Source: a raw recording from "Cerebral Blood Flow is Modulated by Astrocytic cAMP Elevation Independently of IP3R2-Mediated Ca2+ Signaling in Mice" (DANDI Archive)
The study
The authors ask whether a rise in astrocyte cAMP changes the diameter of brain blood vessels in mice, and whether this needs calcium release through the IP3 receptor type 2 (IP3R2). cAMP is raised with bPAC, a blue-light-driven enzyme; IP3R2 knockouts, startle and whisker stimulation serve as comparisons.

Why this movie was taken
It is one of several startle sessions in wild-type and IP3R2 knockout mice. This is a wild-type male, about 20 weeks old; no blue-light pulse is listed. Somatosensory cortex is seen from above by one-photon macroscope. Left: fluorescence of a red astrocyte calcium indicator, brighter as calcium rises; vessels are dark and single cells are not resolved. Right: smoothed brightness change from the first 30 s, black -5% to white +5%, mid-grey none, with each pixel's slow trend removed. Blood volume, movement and residual bleaching also change brightness; motion is not corrected. The whole recording is shown, 0 to 370 s; ten raw frames (5 per s) are averaged per movie frame, about 2 s each, so brief events are blurred. Startle times and scale are not stored; whether the mouse was awake is not stated. It may be uneventful.

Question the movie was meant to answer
Does the astrocyte calcium signal change during a startle session in a wild-type mouse, and if so when and where?

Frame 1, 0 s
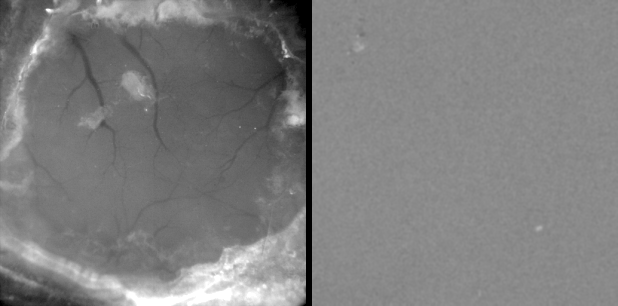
Astrocytes in this wild-type mouse's somatosensory cortex are near their reference calcium level: the change map is almost uniformly mid-grey across the window, with no patch of cortex standing out. That is a weak statement of rest, because this frame belongs to the 30 s that define the baseline, and slow trends have been removed.

The astrocytes form a continuous sheet whose pooled indicator signal gives the cortex its even glow. Pial vessels branch across it as dark lines, since blood carries no indicator and haemoglobin absorbs light. Astrocyte endfeet wrap the vessels penetrating below, but neither they nor single cells are resolved here.

In other work on awake mice, startle drives locus coeruleus neurons to release noradrenaline widely. It acts on astrocyte alpha-1 receptors, which couple through Gq and phospholipase C to IP3, and IP3R2 then releases calcium from the endoplasmic reticulum. This animal has IP3R2, so a startle could produce a rise lasting seconds over much of the cortex at once, provided arousal is not suppressed by anaesthesia.

A blood-volume increase would instead tend to dim the signal, most strongly along vessels, while movement should leave paired light and dark edges. The few small spots now on the map are too isolated to indicate a cortical response.

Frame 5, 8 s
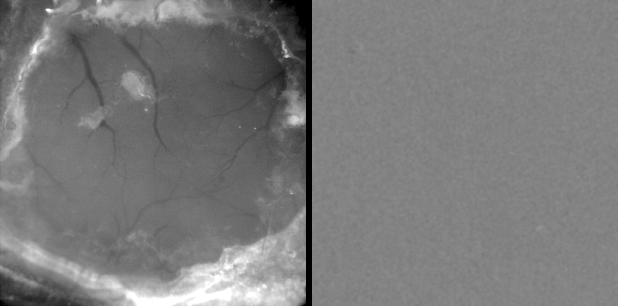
The astrocytes stayed near their reference calcium level over these 8 s, with no rise in any patch of cortex and no wave spreading between regions. The change map does darken very slightly, by a few tenths of a percent at most, but evenly over cortex and the surrounding rim alike. A drop shared with tissue outside the window is more likely residual bleaching or a lamp change than astrocytes lowering their calcium. The pial vessels keep their course and apparent width, and no vessel pattern or paired edges appear on the map, so neither a large blood-volume change nor movement is evident.

The small spots noted at 0 s fade steadily. They sit at or near the margin of the window, so they probably reflect local fluid, tissue settling or a optical change there rather than astrocyte signalling, though the map cannot prove this.

There is thus no sign yet of the broad noradrenaline-driven rise a startle could evoke. Because this is still the baseline period and startle times are unknown, that does not show the pathway is unresponsive.

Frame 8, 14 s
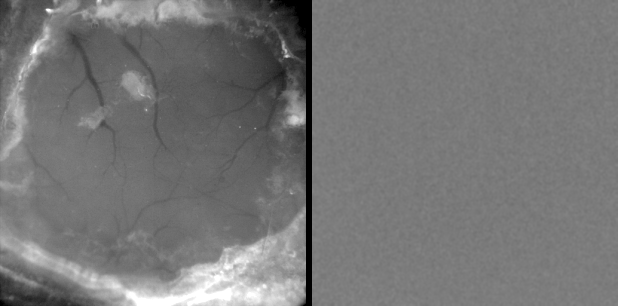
The astrocytes still show no calcium rise: between 8 and 14 s no patch of cortex brightens on the change map and no front crosses it. The map darkens by only a few tenths of a percent, mostly in the last couple of seconds. The drop extends over the rim outside the cortical window as well, so lamp drift or residual bleaching explains it better than astrocytes lowering their calcium together. A small cortical contribution cannot be excluded.

The pial vessels keep their course and apparent width, and none is traced on the map. A blood-volume increase would probably dim the vessel-rich cortex more than the rim, so it is a poor explanation too. The small marginal spots have now faded into the noise, which fits a slow local settling rather than signalling.

This remains the reference period, so the quiet says nothing yet about how these astrocytes respond to startle.

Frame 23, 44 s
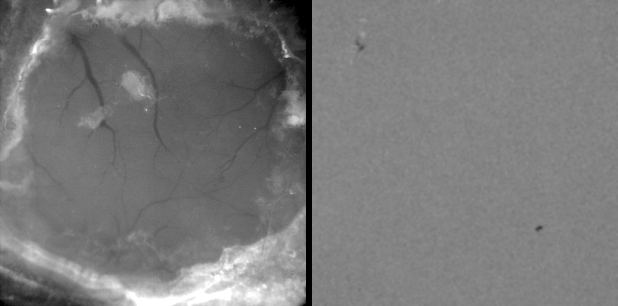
The large pial vessels change briefly at 38 s, while the astrocytes show only a marginal brightening. At 38 s both vessels, and fainter ones toward the right margin, darken along their length by roughly 0.2% relative to the cortex beside them. They recover within a few seconds without measurable widening. More absorbing blood would do this. So would a slight change of focus, which is hard to dismiss because fine detail outside the cortex also sharpens; sideways movement is not detectable.

The timing matters. Four other startle recordings in this dataset, from wild-type and knockout mice, brighten at about 38 s and every 60 s after, so a startle is probable here although its time is not stored. This cortex lightens by about 0.2% in the same 2 s step, slightly more than the rim. That could be a small noradrenaline-driven calcium rise, but it is close to flicker, and by 44 s the rim has caught up.

The mixed spot beside the upper-left margin strengthens slowly, probably through local fluid or tissue displacement. The dark spot inside the lower-right margin has no matching dimming in the fluorescence, so it probably comes from trend removal. A pinpoint flash at 40 s lasts one frame and is probably a particle or detector hit.

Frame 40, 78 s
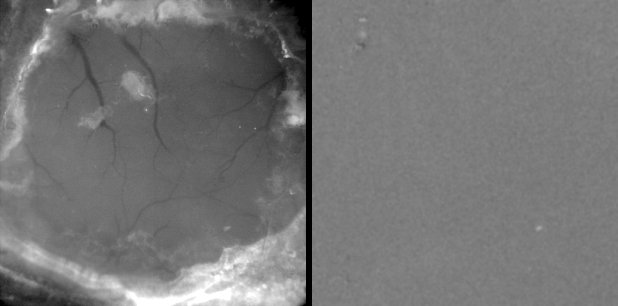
The astrocytes again show no clear calcium response across the cortex from 44 to 78 s. No patch of cortex rises and no front crosses it. The map ends a few tenths of a percent darker over cortex and rim alike, which favours lamp drift or bleaching. The pial vessels show no visible dilation or constriction.

The one abrupt event is local. Between 64 and 66 s a small structure near the lower-right margin, already faintly visible, brightens in place. Its excess over the neighbouring tissue nearly triples within one 2 s step, its peak stays in the same spot, and it holds its new level to 78 s without spreading. It did not drift in, so arriving debris is unlikely. A focal calcium rise in one damaged or indicator-filled cell or small cluster could do this, though calcium normally falls back within seconds to tens of seconds. A local optical change, such as refocusing or fluid clearing from above the structure, is also possible.

The map exaggerates its course: the spot looked ever darker beforehand and fades after 66 s, because subtracting a smooth trend from a step produces both effects. The step does not fall at the likely startle time of 38 s.

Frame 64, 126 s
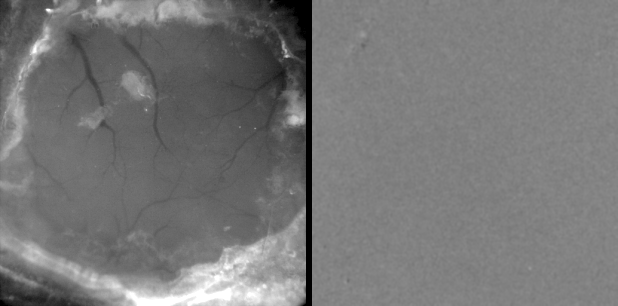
The large pial vessels fluctuate several times in this interval, while the astrocytes show no clear calcium rise. Both vessels darken slightly against the neighbouring cortex at 98 s, turn lighter than it at 100 s, and darken again at 110 to 112 s; a trace remains along the left one at 118 s and neither stands out by 126 s. The changes are about 0.1 to 0.3%, and the vessels show no measurable change of width.

More absorbing blood, through slight dilation or a rise in blood volume, would dim the light this way, and less would lighten it. A small focus change could do the same, and detail on the rim sharpens at 98 s as well; sideways displacement is too small to measure. The 98 s change comes 60 s after the one at 38 s and falls on the schedule at which other startle recordings in this dataset brighten, so a startle may have triggered it. The 110 s dimming, 12 s later, could be a delayed vascular response or spontaneous vasomotion.

The cortex lightens by about 0.3% at 100 s, but the rim follows by about three quarters as much and the change is gone within a few seconds. Blood dimming could also hide a weak astrocyte response. The patch near the lower-right margin vanishes from the map yet persists in the fluorescence, as trend subtraction would produce.

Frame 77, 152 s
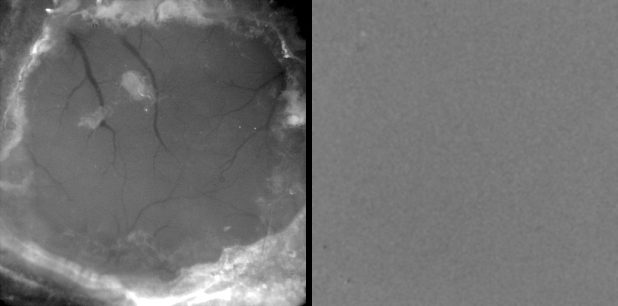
The astrocytes show no calcium event from 126 to 152 s. No patch of cortex brightens and no front crosses it. The change map wavers by a few tenths of a percent and ends slightly darker, but cortex and rim shift together and by little more than the flicker between neighbouring moments. Lamp or detector fluctuation remains the simplest explanation.

The large pial vessels, which fluctuated between 98 and 118 s, show no further clear dimming, and their width looks unchanged. Those changes were therefore brief, as vasomotor fluctuations or slight focus changes might be; they were not the start of a sustained rise in blood volume.

A pinpoint dark spot becomes clearer on the lower-left rim of the map, while the mixed spot near the upper-left margin weakens. The first lies outside the exposed cortex and does not dim in the fluorescence, so trend removal is likelier than astrocyte signalling. No step in this interval falls on the 60 s schedule of the likely startles, so quiet astrocytes are what one would expect here.

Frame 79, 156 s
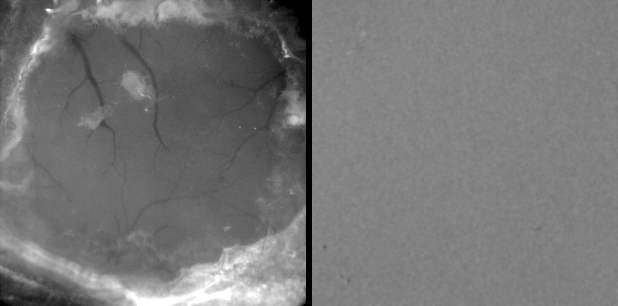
The astrocytes may be starting a weak, widespread calcium rise, but it is not yet distinguishable from a change in the lamp or detector. From 152 to 154 s the change map hardly moves. By 156 s it has lightened by roughly half a percent, arriving within one 2 s step and perhaps slightly more strongly over the left and central cortex. No front crosses the tissue.

Near-simultaneous brightening is what noradrenaline released across the cortex could produce through IP3R2. However, the rim brightens too, and earlier shared shifts were only a little smaller. A fall in blood volume could also brighten the cortex, but the pial vessels keep their apparent width and are not traced on the map. Nor are there new paired edges to suggest movement.

A calcium response should persist for several seconds and grow in the cortex relative to the rim; a lamp fluctuation need not. The fixed dark spots on the lower-left rim remain, unrelated to this change.

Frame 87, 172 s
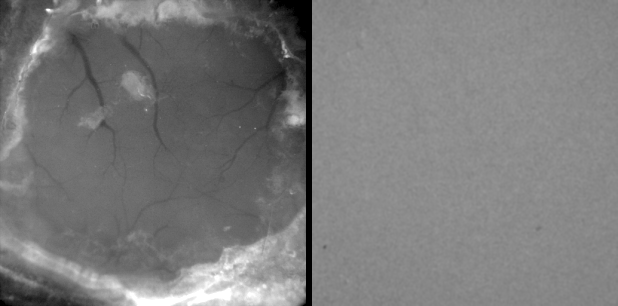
The large pial vessels change again at 158 to 160 s, and the astrocytes may be raising their calcium weakly. At 158 and 160 s both vessels darken along their length by about 0.2% against the cortex beside them, and they are no longer traced by 162 s. Neither measurably widens. This falls 120 s after the 38 s dimming, on the 60 s schedule at which other startle recordings in this dataset brighten, so a startle is a reasonable guess. A brief rise in blood content during arousal fits; a slight focus change from a flinch remains possible, although sideways movement is not detectable.

The cortex stays about 0.1 to 0.2% above reference from 156 to 166 s and returns by 168 s. The rim rises too, though less. That duration would suit a weak noradrenaline-driven calcium rise, but the excess over the rim is under 0.1%.

At 172 s the cortex lightens more, by about 0.4% in one 2 s step to half a percent above reference, with the rim rising about two thirds as much. Scattered cortical light can reach the rim, so this sharing does not rule out astrocytes. A single step 14 s after the likely startle cannot separate a calcium transient from lamp, blood or movement.

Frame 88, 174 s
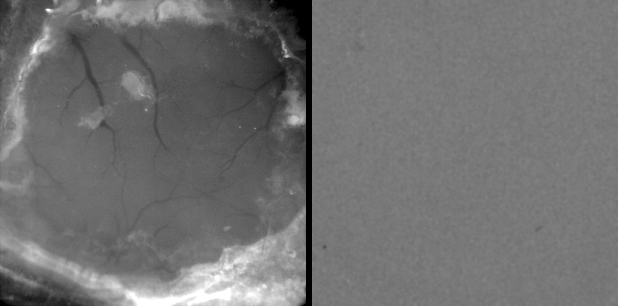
The astrocytes did not sustain the possible calcium rise of 172 s. By 174 s the change map has dropped by about 0.8%, ending about 0.3% below its reference, and the rim falls by about 0.6%. A noradrenaline-driven, IP3R2-dependent response usually lasts several seconds in other work, because calcium must be pumped back into the endoplasmic reticulum and out of the cell. Losing the whole signal within one 2 s step, and overshooting below the reference in tissue outside the window too, fits a lamp or detector step better. A very brief calcium transient at 172 s, ending as the light dropped, is not strictly excluded.

A surge of blood is also a poor explanation for the darkening: the large pial vessels are not traced on the map and keep their apparent width. No paired edges mark a movement. The smudge near the upper-left margin shows slightly more clearly, but it is fixed and local, so it is not evidence of astrocyte signalling.

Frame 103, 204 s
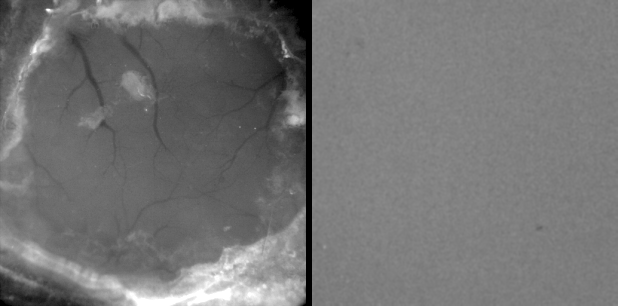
The astrocytes show no calcium rise from 174 to 204 s; the whole field instead sits dimmer for about 28 s. After the drop at 174 s, cortex and rim stay about 0.3% below reference on average, with a partial recovery at 180 s and the lowest point, about 0.5% below, at 190 to 192 s. The field returns at 202 s, and the cortex is about 0.1% above reference at 204 s. Cortex and rim fall to almost the same depth. Scattered cortical signal should be weaker on the rim, so a temporary lamp or detector state explains this better than falling calcium or rising blood volume. The pial vessels keep their apparent width and are not traced on the map.

The return at 202 to 204 s is mainly recovery from that dim state, which makes it weak evidence of calcium release through IP3R2.

From 186 to 202 s tissue outside the upper-left margin lightens by about half a percent relative to the cortex, then fades. Fluid or tissue movement there is likelier than astrocyte signalling.

A pinpoint on the lower-left rim brightens abruptly in the fluorescence between 180 and 184 s, turning from dark to light on the map. Its earlier darkness was therefore produced by trend subtraction around a step, perhaps from a particle or the detector.

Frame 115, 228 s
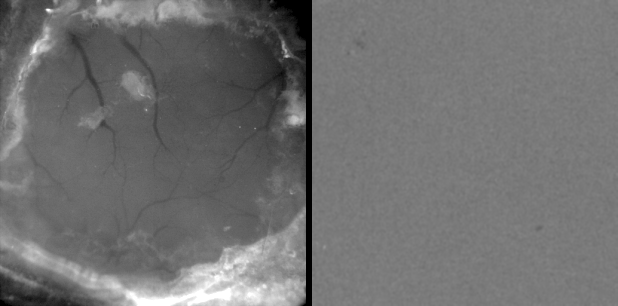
The astrocytes show no sustained calcium rise between 204 and 228 s. The cortex stays about 0.1% above reference from 204 to 210 s and drops back by 212 s. The map then wavers by a few tenths of a percent and ends slightly darker than at 204 s. A few seconds would suit a brief noradrenaline-driven release of calcium through IP3R2, but the rim rises and falls with the cortex, remaining only about 0.1% lower, and the brightening follows directly on recovery of the whole field. Lamp or detector fluctuation remains the better explanation.

At 218 s, the next time on the 60 s schedule of the likely startles, the cortex lightens by less than 0.2% above the preceding seconds for a single frame. The left large pial vessel darkens at most faintly, and both vessels keep their apparent width. Any response to a startle here is within the noise.

The mixed spot near the upper-left margin strengthens gradually without spreading, probably from slow fluid or tissue movement. The patch near the lower-right margin stays bright in the fluorescence but dark on the map, as over-subtraction after its earlier step would produce, so this darkness need not mean falling calcium.

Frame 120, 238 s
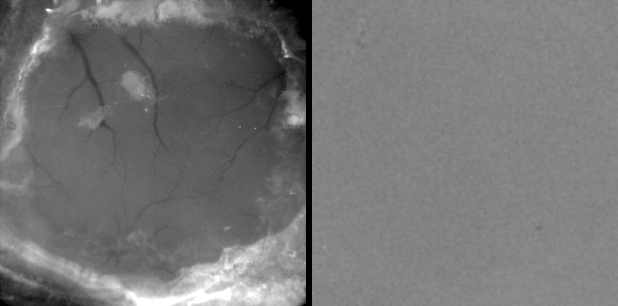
The astrocytes still show no clear calcium response. From 228 to 236 s the cortex sinks to about 0.35% below its reference, then lightens by about 0.45% in one 2 s step at 238 s. The rim has already begun to lighten at 236 s, and by 238 s it stands 0.2 to 0.3% above reference while the cortex stands about 0.1% above. A lamp or detector change again explains this better than calcium release through IP3R2, which should favour the cortex where astrocytes carry the indicator. A single time point cannot show whether it will last.

The large pial vessels keep their apparent width. A very faint darker trace at 232 s is close to noise, so there is no convincing change in blood volume. The spots near the upper-left and lower-right margins stay fixed without spreading, which gives no reason to reinterpret them as astrocyte signalling.

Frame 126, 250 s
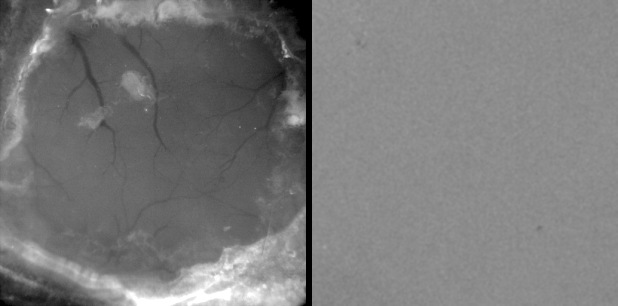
The astrocytes may look active because the cortex stays brighter, but the whole field has brightened with them. The step at 238 s does not reverse: the cortex remains 0.1 to 0.3% above reference through 248 s and reaches about half a percent at 250 s, and the rim holds almost the same level. Persistence for 12 s would suit noradrenaline-driven, IP3R2-dependent calcium release. The sudden onset and equal share on the rim do not, because even scattered cortical signal should be weaker there. A new lamp or detector level is therefore likelier, with any calcium change too small to separate from it.

The final rise, from a slight low at 246 s over two successive steps, is shared by most of the rim, although the lower-left corner lags by about 0.15%. If real, that lag would favour indicator-bearing cortex, but it is close to noise. No patch leads and no front crosses the cortex.

The large pial vessels keep their apparent width and are not traced on the map, so falling blood volume is not an evident cause. The fixed marginal spots neither spread nor move.

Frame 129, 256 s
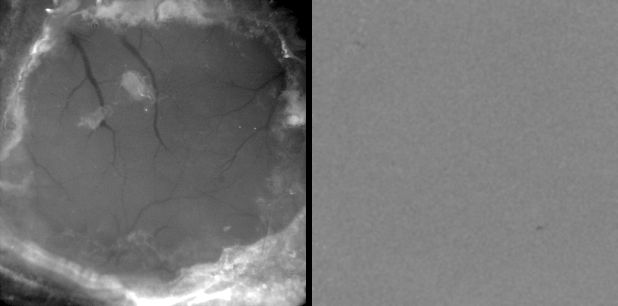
The astrocytes did not develop a distinct calcium rise after 250 s. The change map darkens at 252 s, lightens again at 254 s and darkens at 256 s, by about 0.2 to 0.3% each way, with the rim following by a smaller amount. Throughout, cortex and rim both remain above the level they left at 236 s. Calcium released through IP3R2 and then cleared by pumps would be expected to rise and decay over several seconds across the cortex. Alternation between successive 2 s steps on top of a raised level shared with the rim fits lamp or detector fluctuation better, although blood or movement could add to the faster flicker.

This flicker sets a practical limit: an astrocyte response of a few tenths of a percent could be hidden in it unless it persisted or differed from the rim. The large pial vessels keep their apparent width and are not traced on the map, so blood volume shows no evident change. The marginal spots remain fixed.

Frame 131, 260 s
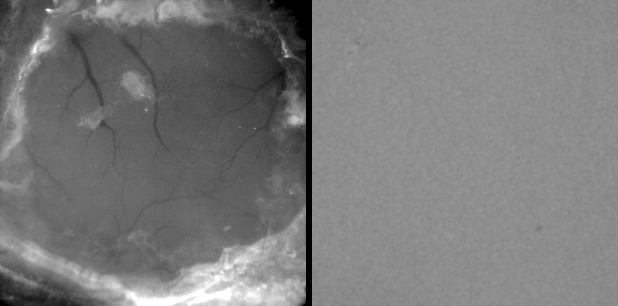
The astrocytes show another slight, cortex-wide lightening rather than a clear calcium response. The change map rises in two successive steps from 256 to 260 s, by a few tenths of a percent in all. No patch leads, no front crosses the cortex and the rim brightens too. The same two-step rise before 250 s reversed at once, so lamp or detector fluctuation remains the likelier cause. Calcium released through IP3R2 is not excluded, but it would have to outlast the next few seconds and separate from the rim.

The left large pial vessel may leave a very faint darker trace on the map at 260 s, as it did more clearly around 110 and 158 s. If real, a small rise in blood content or a tiny displacement could explain it, but it is close to noise and the vessel does not visibly widen. The fixed marginal spots do not spread.

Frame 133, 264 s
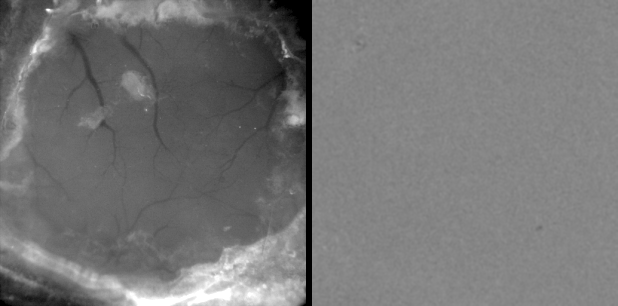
The astrocytes did not carry the slight lightening of 260 s into a calcium response. The change map darkens in two successive steps, at 262 and 264 s, by roughly 0.35% in all, and ends about 0.2% above its reference, still on the raised level that began at 238 s. The rim falls with the cortex to the same level, and no patch lags or holds its brightness, as a decaying calcium signal confined to indicator-bearing astrocytes should. The 260 s lightening therefore fails the persistence test set then, and lamp or detector fluctuation remains the simplest cause.

The left large pial vessel shows no convincing trace on the map at 262 or 264 s and keeps its apparent width, so its very faint darkening at 260 s was probably noise, or a change in blood content too small and brief to follow. The fixed marginal spots do not spread. A weak response through IP3R2 could still lie below this flicker.

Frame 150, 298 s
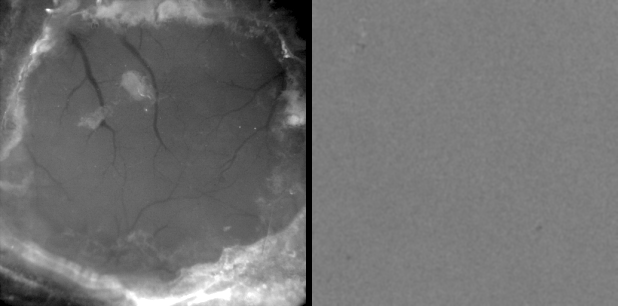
The astrocytes still show no clear calcium response from 264 to 298 s. The raised level that began at 238 s continues, then ends in one 2 s step at 294 s, when cortex and rim fall together by about a quarter of a percent. Both stay near reference to 298 s. A plateau of nearly a minute with an abrupt start and end, equally strong outside the cortex, points to the lamp or detector rather than IP3R2-dependent release.

On that plateau the cortex lightens at 278 and 286 s, by about 0.3% each time, falling back by the next frame. The rim rises by roughly half as much. The first falls on the 60 s schedule of the likely startles, and the left large pial vessel darkens very faintly then, so a small response is possible; neither signal stands clear of the flicker. Vessel widths look unchanged.

Beside the upper-left margin, faint light specks appear near the mixed spot by 276 s, probably from slight fluid or tissue movement. A dark pinpoint visible on the lower-left rim at 292 and 298 s lies apart from the earlier one, which is still faintly light, so it is a separate local artefact and not a return of the first.

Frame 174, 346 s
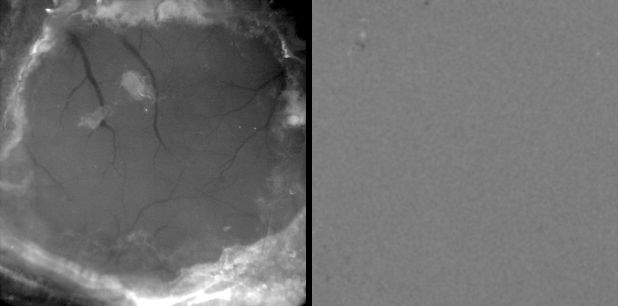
The large pial vessels lighten briefly at 338 to 340 s, while the astrocytes show no sustained calcium response. Both vessels stand about 0.1 to 0.2% lighter than the cortex beside them, opposite in sign to their dimming at 38 and 158 s, and the trace is gone by 342 s. Slight constriction or less blood would do this. A small focus change is at least as likely, because detail on the rim blurs at the same time. Vessel width shows no measurable change.

The moment falls on the 60 s schedule of the likely startles. The cortex lightens by nearly 0.3% in the same step and the rim by less, but within 2 to 4 s the cortex is back near its reference. An astrocyte contribution is possible but cannot be separated from blood, focus or lamp changes. Otherwise the map is lighter at 306 s and 0.2 to 0.4% darker from 314 to 336 s, with the rim following the cortex.

Near the upper-left margin, adjoining light and dark spots strengthen together, which suggests slow tissue or fluid displacement. The lower-right patch fades from the map but persists in the fluorescence, again consistent with trend subtraction.

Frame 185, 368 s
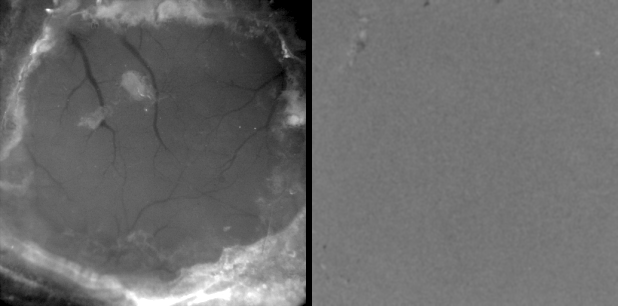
The astrocytes show no clear calcium response as the recording nears its end. From 346 to 362 s the change map only flickers, then it darkens to about 0.3% below its 346 s level by 368 s. The upper rim darkens as much as the cortex, but the lower rim by less than 0.1%. No pial vessel is clearly traced or measurably changes width. An uneven light change, movement or a brief rise in tissue blood could do this; falling calcium is not needed, and so small a dip cannot tell them apart.

The paired light and dark spots at the upper-left margin lengthen along it, and a light speck strengthens near the upper-right margin. Both suggest slow displacement of tissue or fluid.

So far, no cortical brightening both persisted and clearly separated from the rim. This argues against a large, sustained, IP3R2-dependent rise, but not against a brief one or one of a few tenths of a percent. Without recorded startle times or arousal state, it cannot show that these astrocytes failed to respond to startle.

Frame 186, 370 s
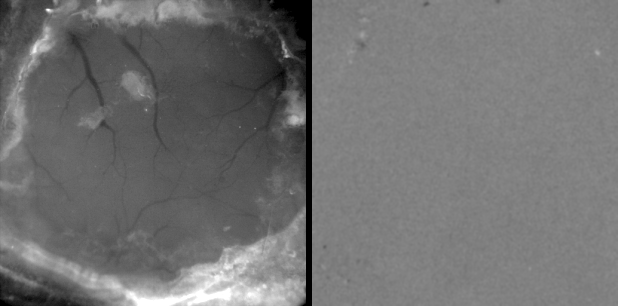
The astrocytes show no calcium event that can be followed in the last 2 s. The change map recovers by roughly half a percent, to its reference or barely above, with cortex and rim brightening together, the lower rim by less. No patch leads, neither large pial vessel is traced, and vessel widths look unchanged, so neither IP3R2-dependent release nor falling blood volume is needed to explain it. The reversal in one step suggests the dip at 368 s was brief fluctuation, not slow drift. Because this is the final frame, a rise beginning here could not be followed. The spots at the upper margins stay fixed, which fits displaced tissue or fluid.

The session's answer is that no clear, sustained calcium rise specific to the cortex is visible, though one of a few tenths of a percent could be hidden. The best hint of a physiological response is vascular: the large pial vessels dimmed at 38, 98 and 158 s and lightened at 100 and 338 s, at or just after the times when other startle recordings in this dataset brighten. Small focus changes from a flinch could explain these too. The dimming at 110 s falls outside that schedule.

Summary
Astrocytes enwrap cortical vessels and, in other work on awake mice, raise calcium during startle through Gq-coupled alpha-1 receptors (PMC6981284). IP3 then opens IP3R2, releasing calcium from the endoplasmic reticulum.

In this movie the astrocytes showed no clear, sustained calcium event. The cortex flickered by a few tenths of a percent. Longer shifts, dimmer from 174 to 200 s and brighter from 238 to 292 s, began and ended abruptly and were equal in cortex and rim, so lamp or detector changes are likeliest.

The large pial vessels dimmed briefly at 38, 98, 110–118 and 158–160 s and lightened at 100 and 338–340 s, without measurable widening. Several of these fall on a 60 s schedule. A small structure near the lower-right margin brightened in place between 64 and 66 s and stayed bright. Spots at the upper-left margin strengthened late, suggesting slow local displacement.

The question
Partly answered. Startle times are not stored, but four other startle recordings in this dataset (two wild-type, two knockout) brighten at about 38 s and every 60 s after. If that schedule applies here, the mean cortical step at those six times is about 0.15%, with 0.07% more than the rim. This is stronger than at other points of the 60 s cycle, but the single events lie within noise. The two other wild-type mice rose by about 0.4%, for roughly 10 s or more.

So a very small, widespread, startle-timed brightening is probable on average, but no single event is convincing. The knockouts also brighten, by 0.4 to 0.7% in the first 2 s, so such a signal cannot be taken as IP3R2-dependent calcium; blood, movement or a light change could contribute. The 172 s spike is off the schedule and was lost by 174 s.

A rise of several percent lasting seconds is excluded. A smaller one could be masked by blood, flicker or trend removal. Sharing with the rim does not itself exclude astrocytes: when blue light raised this mouse's cortex by about 10% in another recording, much of the rim rose 2 to 3%.

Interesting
1. The pial vessels dimmed or lightened at four of the six likely startle times (38, 98, 158 and 338 s). Arousal changing blood content would fit. Confidence in the timing is moderate but in the cause low, because rim detail sharpened or blurred at several of these moments, as a focus change from a flinch would cause. Haemoglobin reflectance imaging and diameter measurements, with pupil and movement recording, would test it.

2. The structure near the lower-right margin was faintly visible before it brightened, and a matching spot lies there in another recording of this mouse. The step is real with high confidence. A lasting calcium rise in a damaged cell or cluster, or a local optical change, are guesses. The unaveraged frames and two-photon imaging could separate them.

3. Two bright patches lie beside or over the large pial vessels, hold their shape from 0 to 370 s and appear in this mouse's other recording. They could be meningeal tissue, regrowth or dense indicator expression. Their stability is clear, but their identity is a guess. Imaging an indicator-free mouse, depth-resolved imaging, or staining for meningeal, immune and astrocyte markers could distinguish these.

